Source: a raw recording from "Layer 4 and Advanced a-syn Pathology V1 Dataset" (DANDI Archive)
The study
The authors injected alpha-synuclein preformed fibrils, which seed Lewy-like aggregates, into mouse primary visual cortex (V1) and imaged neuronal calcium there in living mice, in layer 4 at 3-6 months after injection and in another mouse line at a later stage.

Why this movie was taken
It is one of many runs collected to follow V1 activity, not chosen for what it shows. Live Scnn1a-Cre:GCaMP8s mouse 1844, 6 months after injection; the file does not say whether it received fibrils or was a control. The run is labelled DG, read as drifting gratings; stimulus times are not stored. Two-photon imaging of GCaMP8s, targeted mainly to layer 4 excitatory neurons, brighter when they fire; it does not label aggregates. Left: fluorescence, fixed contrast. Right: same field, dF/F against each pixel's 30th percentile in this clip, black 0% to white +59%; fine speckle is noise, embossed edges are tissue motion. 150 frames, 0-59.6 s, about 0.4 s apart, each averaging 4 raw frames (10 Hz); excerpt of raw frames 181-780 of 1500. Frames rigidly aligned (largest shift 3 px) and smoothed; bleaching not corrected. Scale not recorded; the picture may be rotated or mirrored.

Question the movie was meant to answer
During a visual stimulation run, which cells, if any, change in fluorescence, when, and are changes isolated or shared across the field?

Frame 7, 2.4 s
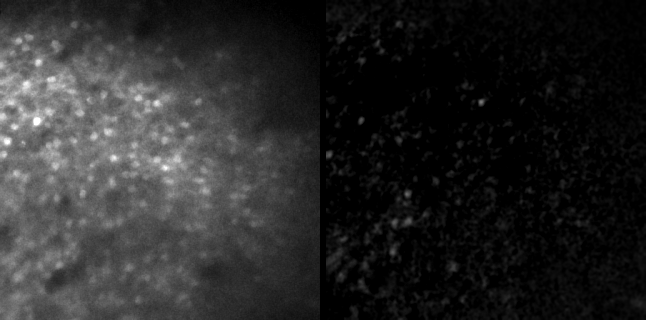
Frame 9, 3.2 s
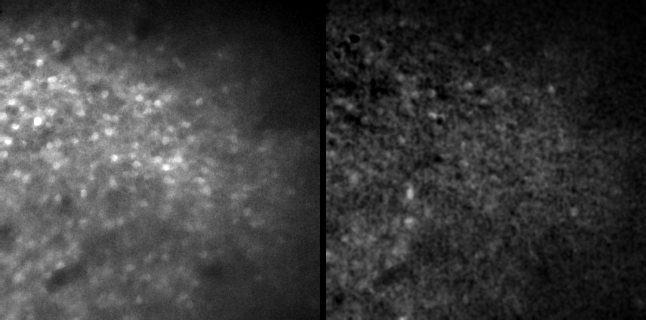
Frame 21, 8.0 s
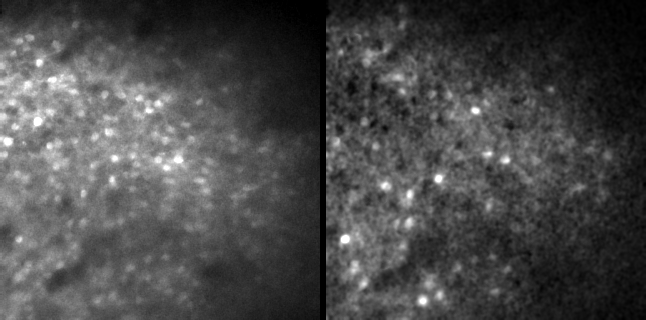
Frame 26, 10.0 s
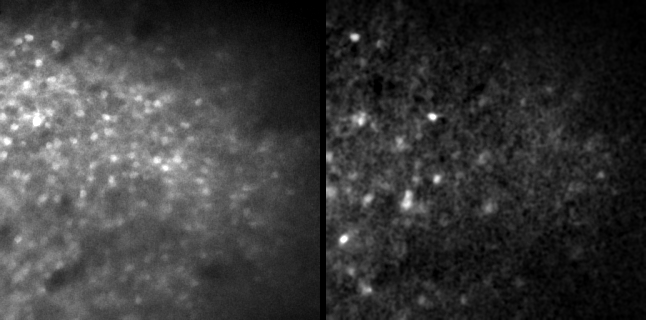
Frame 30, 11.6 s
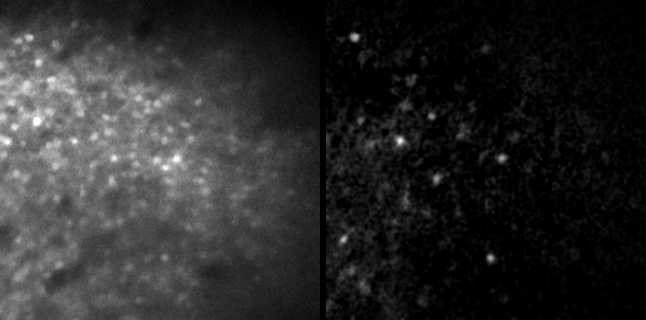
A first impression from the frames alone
The shared layer 4 signal often rises in steps but collapses within one frame, the reverse of a usual calcium transient. In the frames and notes, the diffuse signal often builds over several frames, then falls about 6-13% within 0.4 s (9% at 2.4 s, 11% at 34.0 s, 13% at 38.0 s), with somata sharp. Established: GCaMP responses normally rise faster than they decay, and pooled neuropil should decay at least as slowly as single cells. Inference: either a prolonged drive ends abruptly (stimulus offset, possibly with withdrawn or suppressed input), or part of the step is optical, such as laser power, detector gain or axial movement locked to the stimulus. Proportionality to local brightness fits neuropil but also fits a change in excitation power. The 4 s spacing supports stimulus pacing but does not settle the source. It matters because this is the strongest shared event in the clip.

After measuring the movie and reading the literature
Shared layer 4 glow drops with the stimulus
In mouse visual cortex the diffuse glow shared by the whole field follows a 4-second rhythm that looks set by the visual stimulus, and although several large drops happen within 0.4 s, equally abrupt rises do too, so the drops look more like ordinary shared activity than a reversed calcium signal.

What cannot be tested comes first: stimulus and laser logs, the 10 Hz frames and a calcium-insensitive channel are not available. So stimulus offset as the cause of the drops, the fall time below 0.4 s and axial motion stay open, as does any fibril effect.

The first reader saw the diffuse layer 4 signal build in steps and collapse within one frame. All six cited drops exist, 6.5-13.3%, field-wide. As a general asymmetry the claim fails. Falls and rises match in number, duration and abruptness (14 against 15), the largest step is a 15% rise at 16.0 s, and 2 of the 6 examples keep falling for four more frames.

Timing is what holds. The shared signal follows a 4.0 s rhythm in 5 of 5 grating clips and not in the one spontaneous clip. In this clip's average cycle the fall is 2.8 times steeper than the rise. This is fragile: each half of the clip gives 1.6-1.9, and fixed 0.4 s averaging can turn a symmetric square wave into 1.98. One of the four other grating clips has an interval above 1, and one reverses. Phase clustering of falls is p 0.0015 for the ten largest but 0.06 for 14 or 20.

Is it neural? A gain change must dim everything by the same fraction. In 10 of 10 falls over 6%, quiet cell bodies lost less of their excess over the surround than the surround lost. The slope is 0.30, against 1.00 for injected gain and 0.08 for injected smooth light. So pure gain is excluded and a minor part is not. Steps are also uneven in space, and offsets exclude monitor light. Against my reading: the slow trend, which bleaching should move equally, gave only 0.64 here, and the spontaneous clip has the same slope and equally large steps. The inference is shared calcium activity of neuropil and out-of-focus cells, paced by the stimulus on top of ongoing fluctuations.

The drops need not break indicator kinetics: with a 0.3-0.5 s decay they require a silent floor of about 0.81-0.83 of the median, just under the lowest value seen, though that floor is not measured. The premise that neuropil must decay slowly is unsafe, as the jGCaMP8 paper reports faster transients in fine processes.

The nearest paper opened, PMC5519560, already reports coherent, reliable neuropil responses to gratings in layer 2/3. What is left is layer 4, a faster indicator and an unstable waveform asymmetry. The record does not discuss it. This is mostly ordinary.

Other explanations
1. Laser power or detector gain as main cause, about 6%: fits proportionality; predicts soma excess falling 1:1 and even maps; found 0.30:1 and uneven maps. A minor part, roughly up to 0.45, is not excluded.
2. Monitor light leak, under 2%: would be additive; fitted offsets for the 12 steps tested are -4.6 to +3.1 counts against 20-77 counts of change in the brighter half.
3. Axial motion or focus, about 10%: correlation with template does not fall at the drops and movement against |step| gives r -0.10; but over the clip brightness and that correlation are weakly related (r -0.32 here, -0.13 to -0.50 elsewhere), and no structural channel exists.
4. Blood absorption, about 6%: may be stimulus-locked; normally takes seconds (established knowledge); not measured.
5. Ongoing shared state changes with no stimulus: explain much of the unlocked variance (spontaneous steps -16% and +21%), not the 4-s lock.
6. Fibril effect: not testable, group unknown.
7. Averaging as the source of the apparent asymmetry: 4-frame bins fixed in phase to a 4.0 s cycle can turn a symmetric square wave into a ratio up to 1.98. Covers the half-clip ratios, not the full 2.81.

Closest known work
NEAREST, PMC5519560 (opened): mouse V1 layer 2/3 neuropil under moving gratings is strongly modulated, more reliable than somata and coherent over at least 200 um. Same: shared neuropil signal under gratings. Differs: layer 2/3, OGB and GCaMP6s. Left as new: only layer 4 GCaMP8s and the fall-versus-rise shape, which I did not see in the passages read.
PMC6971207 (opened): Scnn1a-Cre layer 4 neuropil, attributed to labelled dendrites, dissociates from somata. Differs: phase-reversing stimuli, endoscope, learned familiarity.
PMC10060165 (opened): jGCaMP8; strong neuropil signals, faster transients in axons, dendrites and spines, jGCaMP8s half-decay 198 ms in the fly assay. Undercuts the premise that neuropil must decay at least as slowly as somata. The mouse V1 value was not in the passages seen.
PMC8643497 (not opened, abstract): alpha-synuclein seeding and cortical circuits, intrastriatal.
PMC7318612 (not opened, abstract): axial motion artefacts; lead for rival 3.

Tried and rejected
High-pass 'structure gain' looked like gain (slope 0.75), but mixes dark holes in neuropil with somata; separated, quiet somata gave 0.34 and dark structures 0.70, as modulated neuropil would give. Using all 150 bright spots instead of the 75 quietest gives 0.41. Raster-line onset of the drops: no clear break in 4-frame averages, inconclusive. Single-step share against decay ceilings (0.51-0.59 for tau 0.3-0.4 s) would call the 34.0 and 38.0 s drops too fast; it assumes the trough is silent, so the floor calculation replaced it. If the trough were truly silent, that result would count against calcium. Sharp soma offsets are few (14 against 75 onsets), so the falls are not many detected somata switching off together; the detector is less sensitive to slow offsets. Detrending choice does not matter (2.77-2.84).

